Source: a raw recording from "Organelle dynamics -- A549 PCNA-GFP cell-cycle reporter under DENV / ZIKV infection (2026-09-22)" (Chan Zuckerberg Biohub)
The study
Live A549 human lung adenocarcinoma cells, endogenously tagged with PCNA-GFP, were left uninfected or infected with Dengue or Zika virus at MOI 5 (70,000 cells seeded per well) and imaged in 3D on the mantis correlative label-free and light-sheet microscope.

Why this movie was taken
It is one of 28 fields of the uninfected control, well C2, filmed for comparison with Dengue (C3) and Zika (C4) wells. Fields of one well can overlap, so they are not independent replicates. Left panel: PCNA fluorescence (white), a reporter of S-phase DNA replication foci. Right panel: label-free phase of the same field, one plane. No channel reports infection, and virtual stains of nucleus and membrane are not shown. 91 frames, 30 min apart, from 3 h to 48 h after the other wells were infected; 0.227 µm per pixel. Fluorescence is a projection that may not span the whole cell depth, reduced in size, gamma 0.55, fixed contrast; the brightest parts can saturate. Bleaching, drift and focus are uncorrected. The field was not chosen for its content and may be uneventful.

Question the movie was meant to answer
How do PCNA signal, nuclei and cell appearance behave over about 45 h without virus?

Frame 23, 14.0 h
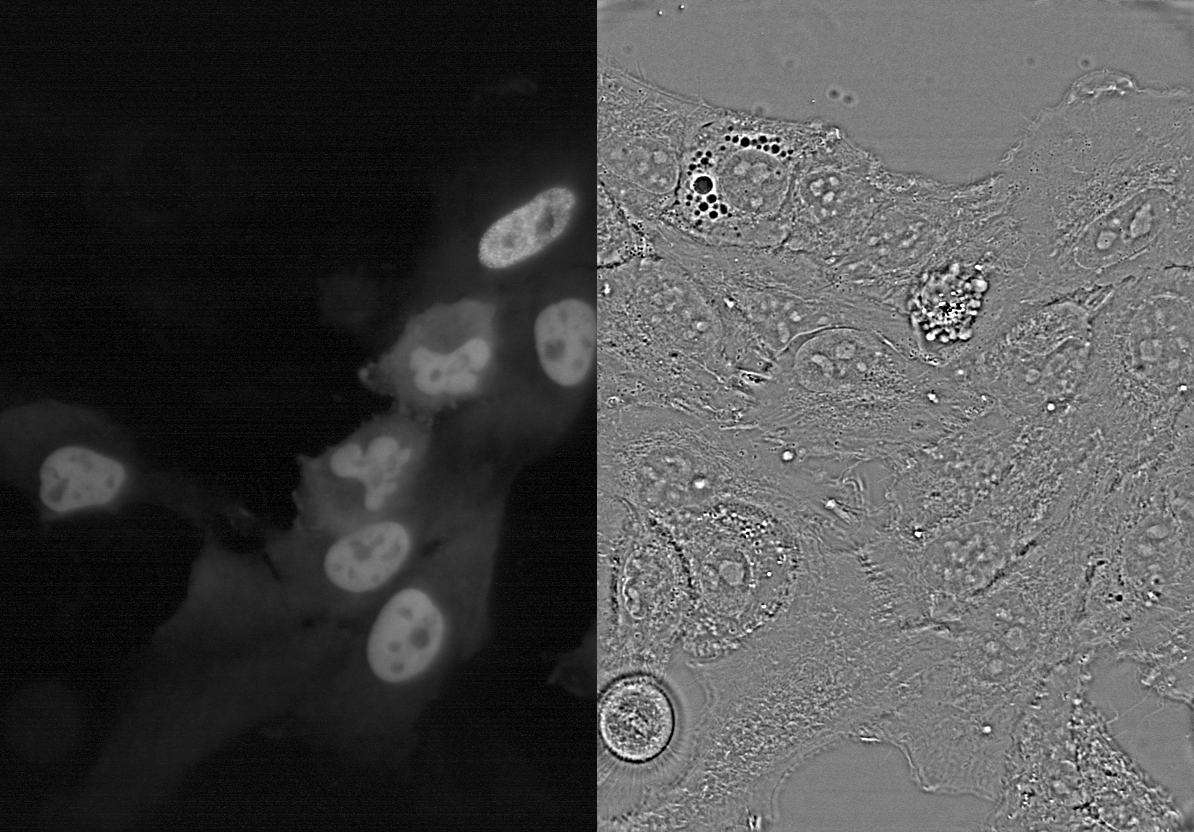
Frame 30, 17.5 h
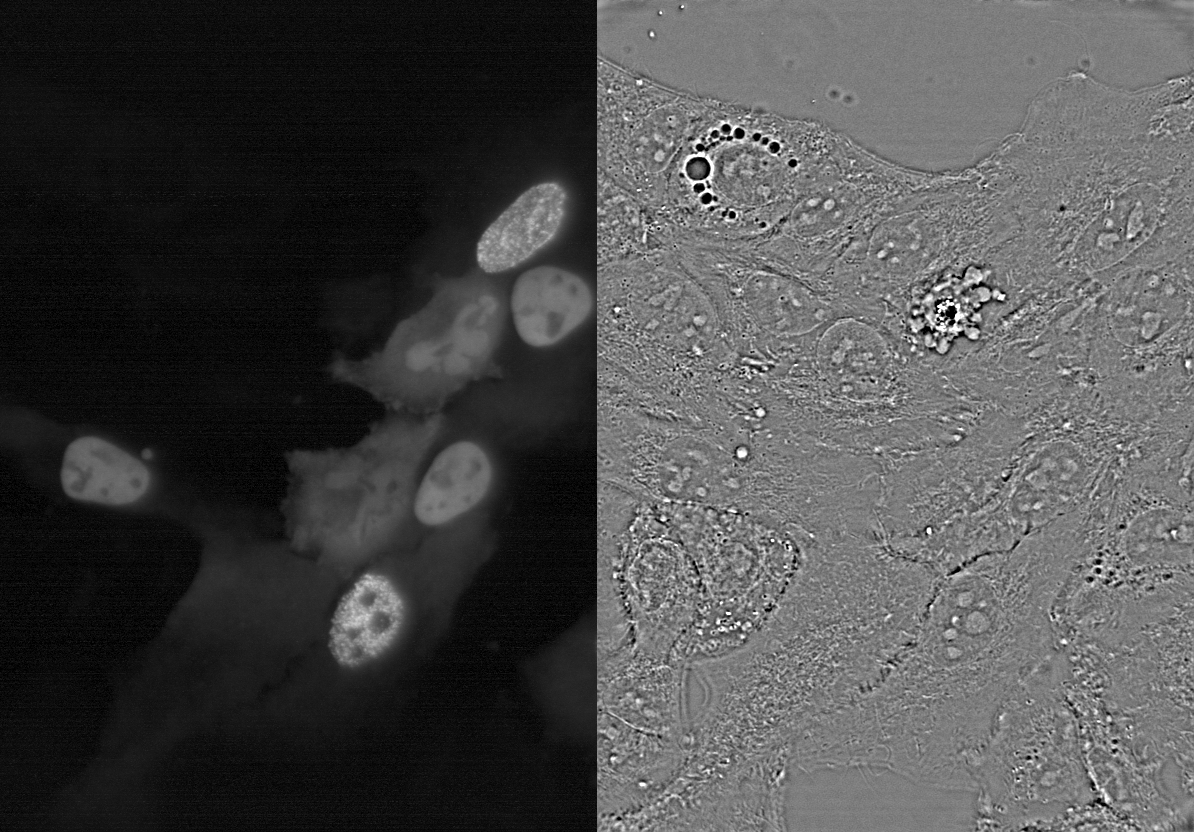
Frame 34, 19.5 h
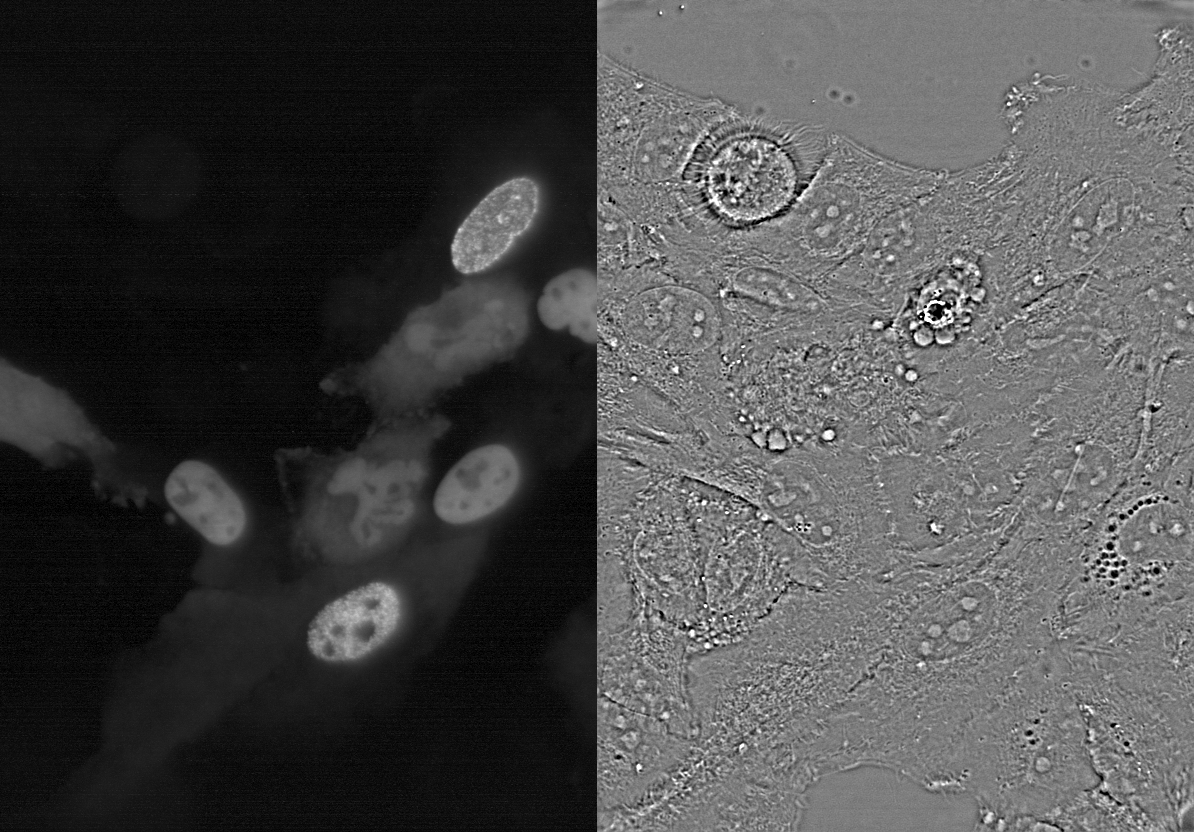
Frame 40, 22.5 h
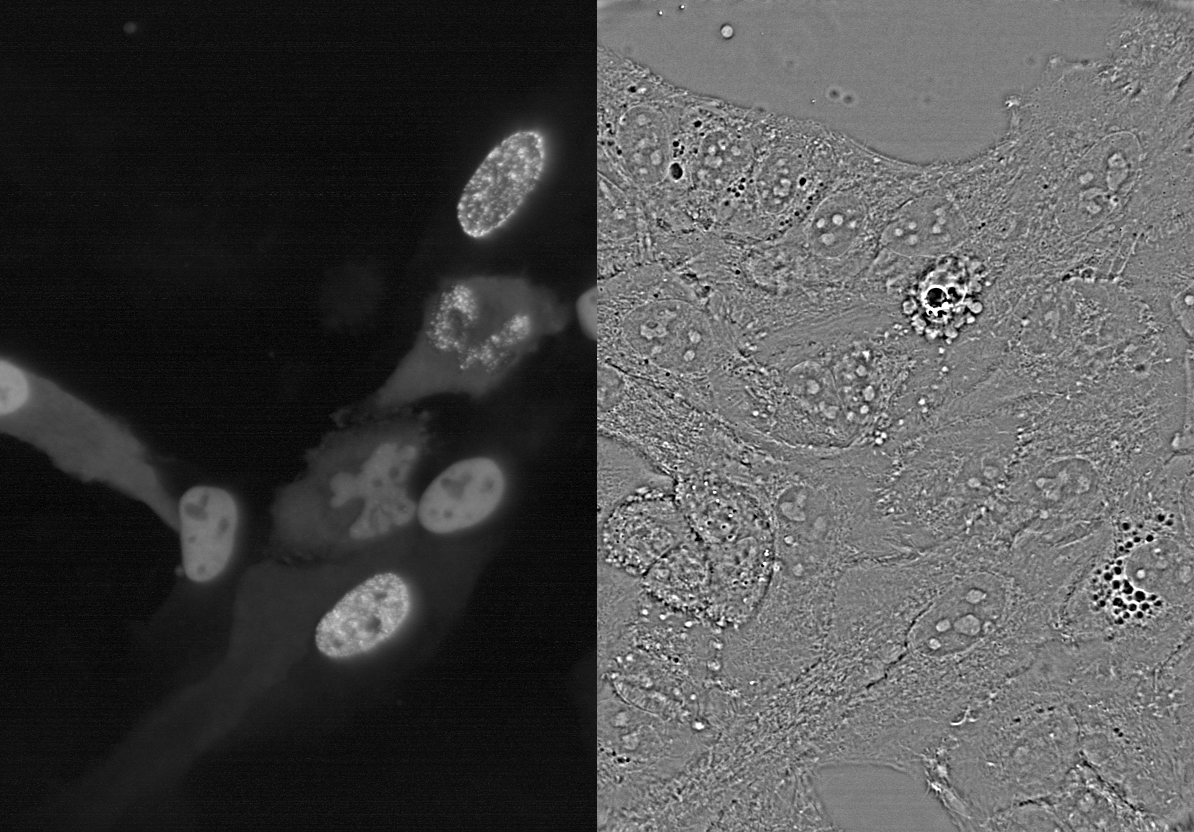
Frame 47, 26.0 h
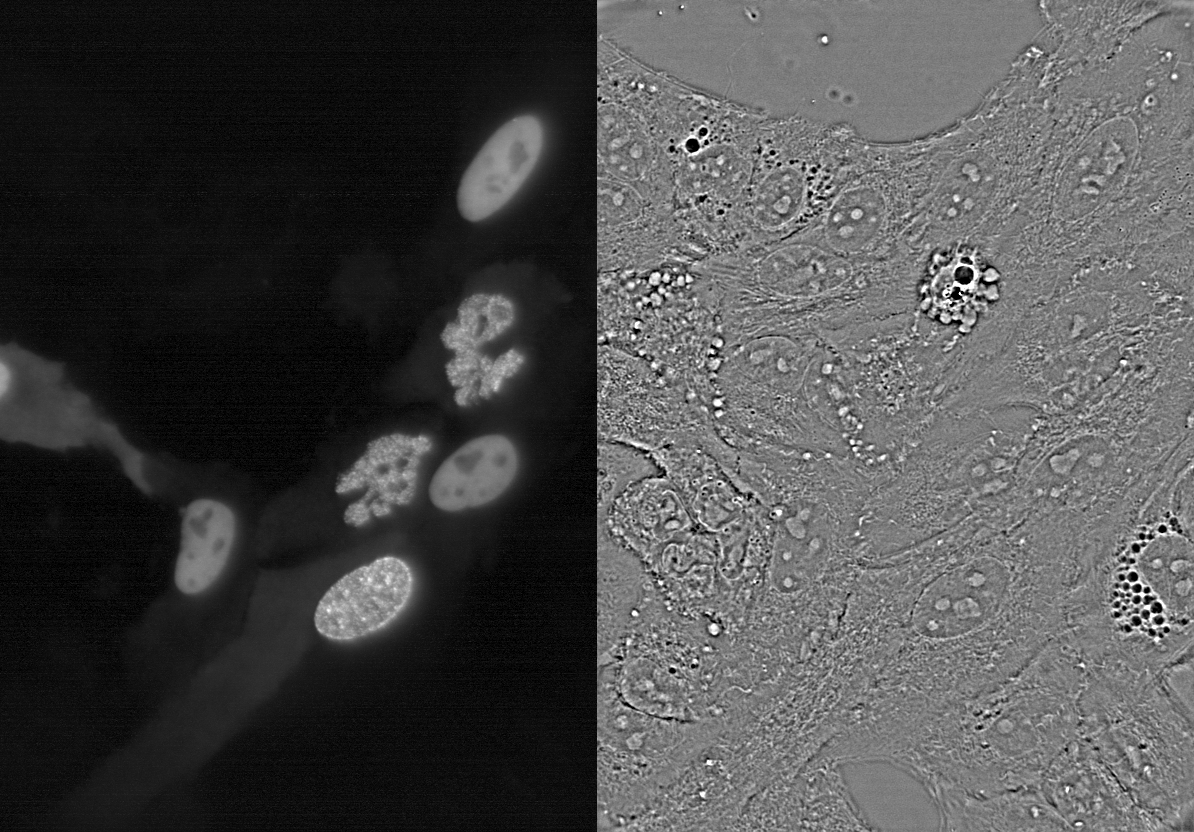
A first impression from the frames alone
Loss of nuclear PCNA occurs only in G1: the same lobed nuclei hold PCNA in S and G2. Frames: the lobed sisters lose and regain enrichment between about 14 and 22 h, before foci appear. From 23 h until mitosis no leak is seen although the nuclei stay lobed. In the upper sister PCNA is diffuse again from 36.5 to 38 h, yet stays concentrated in lobes and bulges, so chromatin binding alone cannot explain retention. The next leak, at 47 h, is again in a cell before visible replication. The lower sister's contrast is recovering just before its foci appear at 23 h. Inference: the envelope seals or strengthens around S entry, or G1 loss reflects weak import or retention rather than rupture.

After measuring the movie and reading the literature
Some lobed nuclei leak PCNA before DNA replication
In five lung cancer cells with lobed or folded nuclei, the nuclear protein PCNA abruptly spilled into the cell body in the hours between division and DNA copying; no spill was seen in the two cells followed onward through DNA copying to division, but these counts are too small to show that the stage itself matters.

The cause and the cell-cycle restriction are untested: no rupture marker was filmed, sampling was every 30 min, and phases were not compared at matched nuclear shape.

PCNA is nuclear and forms foci while DNA is copied, so it shows both cell-cycle stage and loss of the nuclear barrier. Two sisters born at about 10.5 h became deeply lobed. Both lost nuclear PCNA before copying DNA: the lower in one step at 14.5 h (nuclear/cytoplasmic ratio 2.9 to 1.6), the upper in two steps at 17.0 and 18.5 h (4.4 to 2.4; 2.1 to 1.6). One of their four daughters did the same at 47.0 h (2.0 to 1.0). So 3 of 6 lobed G1 cells in this movie lost PCNA. Cytoplasm rose at each first step, but not at the upper sister's second, and it fell later in the daughter. One lobe stayed filled while its neighbours emptied. Local rupture is the best inference, about 75%.

From first foci to mitosis, about 15 h each, no loss was seen in 2 of 2 lobed sisters. The upper sister's PCNA was diffuse from 36.5 to 38.0 h yet stayed in the nucleus and its bulges, so chromatin binding alone does not hold it there. That part of the finding stands.

Other parts do not. The upper sister did not regain enrichment before foci. The cytoplasm drains as PCNA loads on chromatin, which cannot show that a hole closed. The nuclei became rounder in S (solidity about 0.7 to 0.9), though they became less round again late, without leaking, so shape is not a full answer either.

One cell in each of 2 of 5 other movies repeats the loss. In uninfected field 0076 a folded nucleus emptied and refilled over 2.5-5 h without foci, so in that cell resealing did not need S entry. One Zika-field cell also emptied before any foci. Three other uninfected fields gave no clear case, although lobed nuclei are present; the screen was coarse.

All five losses came before visible replication, but the main movie's three would all fall in G1 by chance with probability about 0.25, given roughly 51 G1 and 30 S/G2 lobed cell-hours. Projection can distort ratios, and 30 min sampling can hide brief leaks; an abrupt change with steady neighbours makes artefact unlikely for the G1 losses. The nearest opened paper (PMC10329659) reports G1 as more resistant under forced migration. Spontaneous rupture of weakened, misshapen nuclei is known (PMC11123513). What is left is a small, testable lead.

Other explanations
For the missing S/G2 losses:
1. Chance with few cells (about 40%). For: 0 of 2 cells, probability about 0.25 as above.
2. Rounder, fuller nuclei in S (about 25%). For: solidity rises in both sisters. Against: it falls again late in S and G2 with no leak.
3. Envelope sealed or strengthened at S entry (about 20%). For: bulges keep free PCNA. Against: field 0076 refills in 2.5-5 h without foci, so resealing does not need S entry in that cell.
4. S/G2 losses hidden by chromatin-bound PCNA or by 30 min sampling (about 15%). Against: free PCNA in bulges and G2 stays nuclear.
For the G1 losses:
5. Weak import or retention without rupture (about 15%). For: newborn cells enrich weakly. Against: abrupt loss after hours of enrichment, and one lobe spared.
6. Focus, projection or display (about 5%). The projection may not span the cell and mixes cytoplasm above and below the nucleus, so a cell changing height could alter the ratios. Against: nucleoli and nuclear outlines remain visible, neighbours are unchanged and cytoplasm rises at the same step. The raw volume was not available, so this is not fully excluded.
Virus is not required: 4 of 5 cases are in uninfected wells.

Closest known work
Nearest opened: PMC10329659 (passages), cell cycle and envelope stress in glioblastoma cells. Same: cell-cycle phase versus envelope damage; A549 is in its cell-line panel. Differs: forced migration, gammaH2AX and FUCCI; it concludes that G1 cells are more resistant than S/G2, the opposite direction.
PMC11123513 (passages), review: weakened envelopes can rupture spontaneously, possibly through high curvature and diluted lamins in misshapen nuclei. Its references list AKAP149/PP1 in G1 envelope integrity and BAF localisation in S phase (leads, not opened).
PMC13618999 (passages), rupture review; my search words matched only its references.
PMC4962089 (abstract; cell-cycle words not matched): spontaneous repeated ruptures in lamin A/C deficient cells.
PMC8928808 (abstract only): curvature dilutes lamina and favours rupture.
PMC8657813 (abstract only): transient interphase ruptures and repair.
Left as new: only the lead that, in these unperturbed A549 cells, all five recognised losses preceded visible replication.

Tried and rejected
45-pixel boxes: contaminated by neighbouring nuclei and thin cell edges, replaced by small hand-placed boxes; their contrary values are reported above. First tracking of the lower sister jumped to a round neighbour; redone with a seeded mask. Automated screen: flagged the three known cells (frames 26, 30, 89), but most flags were mitoses, end-of-S transitions or tracking breaks, sorted by eye. Its phase and lobing counts are too coarse for rates. Field 0080 cell with an indistinct nucleus after division: filled slowly, judged ordinary post-mitotic import. Zika S-phase disappearance at frame 55: followed by bright fragments, judged death. No paper on PCNA leakage limited to G1 was found in seven searches; two of those papers and two reviews were opened only by passage.

